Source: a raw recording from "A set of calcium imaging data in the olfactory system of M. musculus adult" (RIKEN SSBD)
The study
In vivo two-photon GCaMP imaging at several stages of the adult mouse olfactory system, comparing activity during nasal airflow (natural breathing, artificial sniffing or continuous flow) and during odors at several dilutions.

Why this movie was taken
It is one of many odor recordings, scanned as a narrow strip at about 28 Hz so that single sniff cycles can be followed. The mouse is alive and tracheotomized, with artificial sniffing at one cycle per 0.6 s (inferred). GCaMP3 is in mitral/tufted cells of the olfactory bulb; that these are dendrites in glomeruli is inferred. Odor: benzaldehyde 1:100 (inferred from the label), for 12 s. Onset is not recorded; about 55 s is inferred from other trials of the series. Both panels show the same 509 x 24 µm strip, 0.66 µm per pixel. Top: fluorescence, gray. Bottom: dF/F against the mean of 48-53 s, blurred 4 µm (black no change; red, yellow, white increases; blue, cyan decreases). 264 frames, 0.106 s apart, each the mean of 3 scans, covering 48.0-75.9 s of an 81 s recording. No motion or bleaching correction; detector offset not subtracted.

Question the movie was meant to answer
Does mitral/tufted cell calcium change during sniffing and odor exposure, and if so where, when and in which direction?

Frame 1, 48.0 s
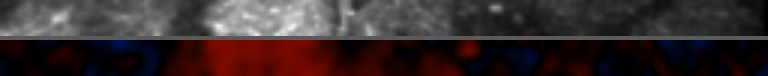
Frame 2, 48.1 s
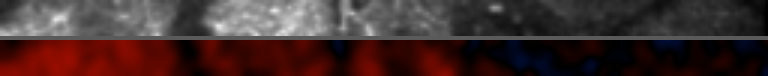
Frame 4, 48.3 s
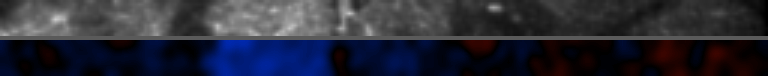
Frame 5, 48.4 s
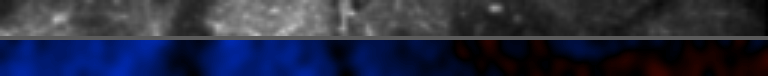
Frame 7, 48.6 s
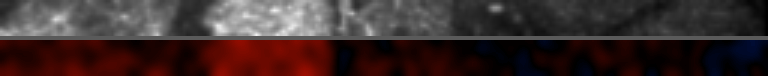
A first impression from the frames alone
Airflow baseline probably hides a large steady calcium load. Seen: sniff cycles before odor move calcium by about 14%, yet the same tufts later sit about 40% below that baseline. The sniff trough is therefore far from the lowest level. Inference: airflow, or intrinsic firing, holds these tufts in a steadily active state and the sniff rhythm is only the modulated part. Inputs may not stop between sniffs. Much of the response to airflow would then be missed by analyses that look only at the oscillation. An unsubtracted positive detector offset would make the true fractional fall larger still.

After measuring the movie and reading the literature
Odor drops one glomerulus far below resting glow
In one spot of a mouse's smell centre, in four of four repeats, a strong odor first brightens the calcium signal and then drives it far below its resting level, showing that the resting signal holds more reversible calcium than its sniff-to-sniff ripple suggests, although most of it could come from sniff pulses smeared by slow decay and airflow was never switched off to test the cause.

The test that would settle the cause, stopping the airflow in this field, is not available. What follows concerns one glomerulus of four, in four of four trials of one odor in one field.

This glomerulus pulses with each artificial sniff. Benzaldehyde makes it flash to about 1.7-1.8 times baseline and then collapse far below baseline until the movie ends. The first reader's numbers hold: in the colour panel the sniff swing is about 14% either side and the floor is 37-42% down. The ratio does not depend on scale: the mean sits 1.3-1.5 full swings above the floor in the four trials, and 1.24-1.56 in 12 of 12 sub-regions.

The fall is very probably biological. The pixels that pulse most fall most, and neighbouring structure is stable. Each trial starts again from nearly the same brightness. At the floor the rhythm is gone while neighbours pulse during odor; it begins to return about five seconds after odor ends. Neighbours dip too after odor, but by only about 20%. Averaging three scans trims the swing slightly and cannot create the pedestal.

So the resting signal includes reversible calcium beyond its ripple. Two steps in the first reading are weaker. First, it need not mean input that persists between sniffs. At F = 0.9 and 1.0 the fall between ordinary sniffs is steeper than the fall during shut-off in 4 of 4 trials and 12 of 12 sub-regions. At F = 1.1 this fails: shut-off is steeper in 7 of 12. Simulation shows that a 60% steady input would give the opposite slopes, but 30% could hide behind a gradual shut-off; the swing itself caps steady input at roughly 24-50%, if the floor means zero input. A steady minority therefore remains possible.

Second, airflow is not shown to be the source. The floor is odor-suppressed, not airflow-free. Flash-then-collapse suggests lost excitatory drive, as when over-stimulated sensory neurons adapt, but inhibition from strongly driven neighbours is nearly as likely. Published glutamate and calcium imaging supports both (PMC8059884).

The general idea is in print. The nearest paper opened, PMC13116878, found that plugging a nostril lowers resting glomerular calcium to 0.78 of control without silencing any glomerulus. Against a sensory source, nerve block left spontaneous firing unchanged in rat (PMC3166066). The likely source paper could not be opened. What is left as new is the swing-to-pedestal ratio in one glomerulus, and a practical caution: the ripple under-reports resting calcium, but the pedestal should not be read as steady input.

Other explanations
1. Unmodulated airflow-driven or intrinsic firing is most of the load (first reader). For: floor far below trough; resting glomerular activity with airflow and intrinsic parts is known. Against: slopes at F 0.8-1.0 and swing cap, both conditional on fast shut-off and a zero-input floor. About 0.2 as the majority; a 20-40% tonic share remains open.
2. Active inhibition pushes calcium below the no-flow level, so the floor overstates any airflow load. For: G2-G4 are strongly excited at the same time; G2/G3 dip after odor. Against: G1 stays at its floor more than 8 s after odor, when neighbours have fallen. The slight deepening after odor is weak evidence because stray light from bright neighbours also falls then (dim region +0.28 to 0). About 0.4 as a main or major part.
3. Focus, bleaching or detector artefact: about 0.03; see observation. 
4. Ambient odor keeps G1 active before the trial: not testable, about 0.1.
Data handling: averaging 3 scans and smoothing shrink the sniff swing somewhat (removing the averaging changes 0.80-1.19 to 0.78-1.21), far too little to create the pedestal. Choice of odor, field and a 48-76 s excerpt cannot create the fall but hides full recovery. An unsubtracted offset changes percentages, not the ratio. A single optical plane and strip cannot separate cell types or exclude local axial motion.

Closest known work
NEAREST, PMC13116878 (opened): resting glomerular calcium, ratiometric Twitch-2B, awake mice, sensory axons plus periglomerular and mitral/tufted cells mixed. Nostril plug lowers the basal ratio to 0.78 of control with no glomerulus silent; intranasal TTX and OSN ablation lower it; cholinergic drive matters. Same: a steady basal load, partly airflow-driven. Differs: awake, mixed cells, slow timescale. In the passages read, no comparison of sniff swing with pedestal; that ratio in one glomerulus is what is left as new.
PMC8059884 (opened): suppressive mitral/tufted calcium responses often accompany reduced glutamate; adaptation grows with concentration. But in anesthetized mice calcium suppression was more frequent than glutamate suppression (1.8% vs 0.7% of pairs), and the authors call this consistent with interglomerular inhibition in a small fraction, which counts against my preferred mechanism.
PMC6597857 (opened): detecting inhalation-linked suppression depends on ongoing baseline calcium; slower inhalation, GCaMP6f.
PMC11908152 (opened): suppressed and non-monotonic mitral/tufted glomeruli, benzaldehyde among the odors, attributed to intra- and interglomerular inhibition (supports rival 2).
PMC3166066 (opened): lidocaine block of the olfactory nerve in rat leaves spontaneous bulb firing unchanged (15.6 vs 14.8 spikes/s), against sensory input as the main source.
PMC7335155 (opened): odor antagonism in OSNs; passages read do not test this.

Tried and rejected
- Bleaching or field-wide drift: rejected.
- Gray panel as absolute intensity: rejected; its black point removes an offset of about 0.4 F0 (colour/gray slope 0.69-0.72).
- G4 offset decay as a second tau: unstable (0.32-2.73 s), not used.
- Tau >=0.4 s gives increasingly negative, impossible inferred input: early decay is nearer 0.3-0.35 s, or the true zero-input floor is lower than assumed. The second would weaken the phasic reading.
- Simulated single and double decays do not fit every feature: swing, peak and slopes together were not matched by one parameter set, so the simulation is a power check, not a fit.
- My earlier view that slopes prove input stops between sniffs: withdrawn after a check.
- Recovery within the movie: only to 0.52-0.58 of baseline in the last second, rising 0.02-0.03/s.

